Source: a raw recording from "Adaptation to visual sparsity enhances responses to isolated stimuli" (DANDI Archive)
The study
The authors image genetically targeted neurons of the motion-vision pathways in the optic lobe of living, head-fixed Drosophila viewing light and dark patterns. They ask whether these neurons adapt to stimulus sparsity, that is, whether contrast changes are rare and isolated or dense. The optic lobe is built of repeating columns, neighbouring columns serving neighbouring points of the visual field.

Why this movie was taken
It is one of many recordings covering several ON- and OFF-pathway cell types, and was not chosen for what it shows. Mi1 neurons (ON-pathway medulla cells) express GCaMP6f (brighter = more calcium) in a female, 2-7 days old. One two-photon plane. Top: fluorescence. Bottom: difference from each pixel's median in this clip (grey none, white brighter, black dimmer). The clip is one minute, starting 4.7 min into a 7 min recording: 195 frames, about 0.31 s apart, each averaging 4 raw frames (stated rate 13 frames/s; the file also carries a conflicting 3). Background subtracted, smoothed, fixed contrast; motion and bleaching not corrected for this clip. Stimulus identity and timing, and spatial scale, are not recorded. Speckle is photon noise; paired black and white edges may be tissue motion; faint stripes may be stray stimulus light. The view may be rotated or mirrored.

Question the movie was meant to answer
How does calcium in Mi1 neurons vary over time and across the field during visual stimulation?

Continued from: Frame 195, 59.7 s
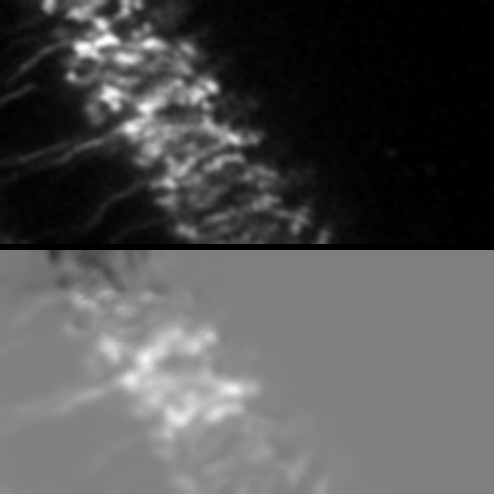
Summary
Mi1 cells repeat once per medulla column, so a row of them maps part of the visual field. In other work, L1 inhibits Mi1 with glutamate, and GABA also helps shape ON responses (PMC6845231); brightening silences L1, Mi1 depolarises, its calcium rises, and it excites T4.

Here Mi1 calcium changed on two scales. The whole row rose and fell together: it dropped to less than half its median at 14.5-15.7 s, was raised from about 17 to 27 s, low across most columns from about 30 to 41 s, then raised again, with a brief dip near 47.7 s. On top of this, groups of neighbouring columns went their own way. Rises moved from the dimmer end toward the middle at 10.2-12.3 s and 16.3-18.8 s, then activity became patchy (19-26 s). The middle switched on abruptly at 43.1 s. By 44.0 s the bright end and middle were high while the dimmer end was low, and after a brief reversal this split held from about 46.5 to 55.1 s. Activity contracted to a central block by 59.7 s. Light and dark acting through L1 is the likely cause, but remains a guess.

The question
The movie answers this partly. About 60% of the variation along the row is all columns changing together, and about 30% is the two ends changing in opposite directions. Changes take from one frame to a few seconds, and some states last many seconds. The best evidence is the row-wide drop at 15 s, the ordered rise ending at 18.8 s, the opposed halves at 44.0 s and the central block at 59.7 s. Movement weakens single-arbor readings, especially around 14.5, 28.6 and 47.7 s and at the bright end. Arbors stay recognisable through the row-wide drops, and specks outside the band keep most of their brightness, so the drops are probably largely real. Without stimulus timing, the movie cannot tie these changes to light, measure response gain or delay, or test adaptation to sparsity.

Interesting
1. Neurites brighten with the columns they enter. The one entering the middle follows the middle columns closely but not the dimmer end, and the one nearer the dimmer end does the reverse. Calcium signals may extend beyond the arbors into cell-body fibres. I am fairly sure of the association, less of its cause, because focus also changes neurite brightness. Sparse labelling, motion correction and a calcium-insensitive red marker would test it.

2. The middle stayed above its median in every frame from 43.1 to the end, over 16 s, longer than GCaMP6f decay should allow. In other work Mi1 settles to a sustained plateau after a light flash's onset transient (PMC13211874), and L1 carries a sustained luminance signal (PMC8967382). In another Mi1 recording of this dataset, by contrast, the whole row gave pulses lasting under a second, about 6 s apart. Maintained light, repeated drive or neuromodulation could explain the plateau. I am confident of the duration, not the cause. Single light steps with voltage imaging, and recordings in darkness, would separate these.

3. Several rises began toward the dimmer end and moved to the middle (10.2, 16.3, 56.3 s). A moving pattern is the simplest explanation; lateral interactions are possible. Over the whole minute, though, neighbouring columns showed no reliable preferred order, so I am sure only of these episodes. Mapping each column's receptive field and reversing stimulus direction would test it.

